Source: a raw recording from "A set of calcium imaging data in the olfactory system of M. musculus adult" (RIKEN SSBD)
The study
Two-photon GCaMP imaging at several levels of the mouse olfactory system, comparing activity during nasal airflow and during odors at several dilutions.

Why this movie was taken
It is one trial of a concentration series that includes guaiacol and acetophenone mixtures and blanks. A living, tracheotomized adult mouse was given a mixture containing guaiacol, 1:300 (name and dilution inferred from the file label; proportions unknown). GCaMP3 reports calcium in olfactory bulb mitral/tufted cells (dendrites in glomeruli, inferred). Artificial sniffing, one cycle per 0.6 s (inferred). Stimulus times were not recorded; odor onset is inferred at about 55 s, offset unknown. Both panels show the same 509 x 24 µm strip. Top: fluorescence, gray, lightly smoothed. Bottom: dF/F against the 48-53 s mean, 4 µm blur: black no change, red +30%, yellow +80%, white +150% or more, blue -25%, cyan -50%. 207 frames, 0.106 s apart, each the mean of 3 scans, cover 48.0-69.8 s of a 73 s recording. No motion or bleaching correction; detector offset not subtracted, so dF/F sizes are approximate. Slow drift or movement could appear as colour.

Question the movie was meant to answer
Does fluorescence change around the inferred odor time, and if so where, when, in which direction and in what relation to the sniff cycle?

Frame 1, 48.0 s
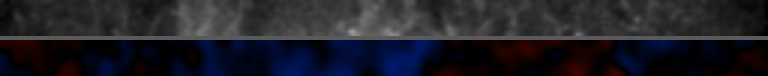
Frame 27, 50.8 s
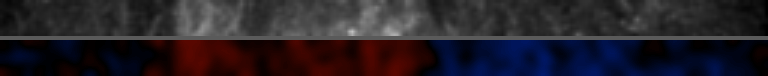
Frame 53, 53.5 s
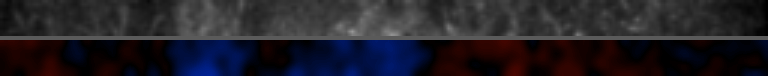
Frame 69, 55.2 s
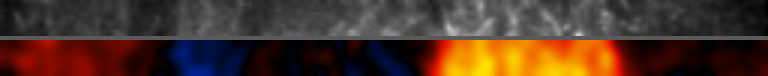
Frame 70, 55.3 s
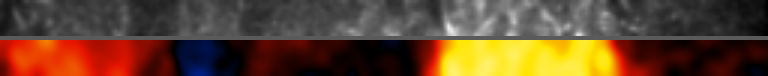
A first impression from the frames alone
Airflow rhythm in the first tuft may be sniff-locked inhibition whose sign flips during odor, rather than delayed excitation. Seen: before odor the first and small tufts dip when the third glomerulus and the tissue beyond peak. During odor the first tuft's pulses fall at the phase used by the tissue beyond: its last pulse is at 61.1 s, and the tissue beyond is high at 61.2 s and then at 0.6 s spacing. After odor the small tuft is again low when the third peaks. Inference: each inhalation could excite one group and suppress the other at the same latency, with odor turning the first tuft's suppression into excitation. The half-cycle shift would then be a change of sign, not of timing. A phase difference between two excitatory inputs is the alternative.

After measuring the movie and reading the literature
Odor shifts a glomerulus half a sniff earlier
In one mouse, an olfactory-bulb glomerulus that brightened late in each odorless sniff brightened nearly half a cycle earlier in all four odor trials, and its clean-air pulses look like brief late rises, not brief early dips, although long-lasting inhibition could give the same shape.

No test here measures inhibition directly, so the cause of the rhythm stays untested. The phase jump itself is well measured.

With no odor, mitral/tufted dendrites in this strip form two groups that brighten in nearly alternate halves of the 0.6 s sniff. The reader's first and small tufts (C, B) peak 0.34-0.47 cycle from the third glomerulus (D), in 5 of 5 trials; the tissue beyond (E) stays close to D. When odor arrives, C's pulses grow about 2 to 2.7 times and move by -0.37 to -0.49 cycle in 4 of 4 odor trials, against -0.01 in the one blank. All 10 sub-blocks of C agree in each trial, and image motion is negligible. The claim covers one glomerulus in one mouse. One detail is loose: C in odor leads E by about 0.1 s.

The reader asked whether C is really suppressed at each inhalation, with odor reversing the sign. Timing allows it: odor peaks land within about 0.05 s of former troughs. But the reader's own refutation test came out against it. Pre-odor C rises faster than it falls in 5 of 5 movies (slope ratio 1.59-1.77), like D; simulated brief dips give 0.55-0.67. In 3 of 4 odor trials C's rhythm returns as peaks growing faster than the floor beneath them. In 4 of 4, C does not fall below its mean trough while D rises 210-380%. Over 68 cycles, larger D pulses bring no deeper C dips.

Results that go the other way matter. Simulated inhibition lasting most of the cycle reproduces the same waveform. In 3 of 4 odor trials C's usual late peak is missing in the first odor sniff, as if odor suppresses or occludes it. The recovery test is moderate, since D's floor also rises and C in the main trial does not recover in the excerpt. E does not show the fast-rise shape clearly.

I conclude that brief early suppression is unlikely, and that C most likely carries a late upward pulse to which odor adds an earlier, larger one. Late input and release from broad inhibition cannot be separated here. The second is in print for mitral cells: odor responses advance in phase, thought to reflect odor input overcoming inhibition present without odor (PMC7378796). Clean-air suppression is also known, but sparse (PMC6597857). The probable source, Iwata 2017, could not be read, and its title suggests phase shifts are its subject (inference). What is left is a repeatable example of a known kind.

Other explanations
A. Sniff-locked suppression of ongoing activity with sign flip, as the reader wrote it: about 0.12. For: odor peaks fall within about 0.05 s of former troughs in 4 of 4 trials. Against: brief dips are rejected by waveform in 5 of 5 movies; recovery in 3 of 4; first-sniff level in 4 of 4. A broad-dip version survives the waveform test.

B. Broad inhibition delays clean-air output; odor excitation overcomes it and advances the phase, as described for mitral cells. About 0.35; it overlaps with the best explanation as its possible mechanism. For: published for mitral cells; the simulated waveform fits; late peak lost in 3 of 4 first odor sniffs. Against: no measured coupling to D or E. Untested by block.

C. Vector sum of a retained late component and a new early component. B's shift is graded: -0.17 and -0.18 cycle in Gua, -0.31 and -0.32 in Acp; in the 2 Acp trials the odor-minus-before vector points to the early phase (-0.02, +0.01 cycle from D), in the 2 Gua trials to +0.13 and +0.10, less exactly early. Partial sign flips plus summation could also be graded.

D. Movement, drift or clock reset: below 0.03. Regions shift in opposite directions in the same trial (E +0.07 to +0.13; C -0.37 to -0.49), the blank shows no C shift, image shifts are tiny.

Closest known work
PMC7378796 (passages opened), nearest opened: sniff-locking of mouse bulb neurons. Same: says mitral cells use phase advance in excitatory odor responses, thought to arise from greater inhibition without odor that odor input can overcome (citing Fukunaga 2012, 2014), and has a section on odor-evoked phase shift in putative mitral cells. Differs: natural breathing and single-cell whole-cell recordings for that result. Left as new: one glomerulus's near-half-cycle jump at a fixed sniff period, in 4 trials.

PMC6597857 (passages opened): GCaMP6f, artificial inhalation. Same: clean-air inhalation can phasically suppress (21 of 231 superficial tufted, 2 of 89 mitral cells). Differs: single cells; the passages read show no change from clean-air suppression to odor excitation.

PMC13116878 (passages opened): glomerulus-specific basal activity with an airflow contribution; no sniff-phase analysis in the passages read.

PMC8059884 (abstract opening only): inhalation-linked glutamate input to mitral/tufted dendrites varies in latency, which makes late excitatory input plausible; it was not opened further.

Iwata 2017: not available, not opened.

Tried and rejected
Cycle-by-cycle coupling of D/E peaks with B/C troughs: no significant negative coupling. D-peak against B-trough was positive (rho 0.25, p 0.04, uncorrected), opposite to inhibition; positive controls D-E 0.45 and B-C trough 0.40.

Large D/E pulse in the blank at about 55.3 s (+0.30, +0.37): C stayed near -0.06 and its next peak was ordinary (+0.14); one event.

Waveform as proof of excitation: rejected, because simulated broad inhibition matches it.

Phase in A: pre-odor amplitude too small (0.03-0.05).

B rhythm late after Acp 1:100 while D is silent (B 0.116, D 0.001): D is not needed, but E stayed active, so other sources remain.

Late-peak loss does not generalise to B: in the Gua trials B's expected peak was present or larger (0.19, 0.20); in Acp it was overrun by the odor response.

Not possible with these files: unaveraged sniff-triggered averages, sniff-rate change, GABA-A block.

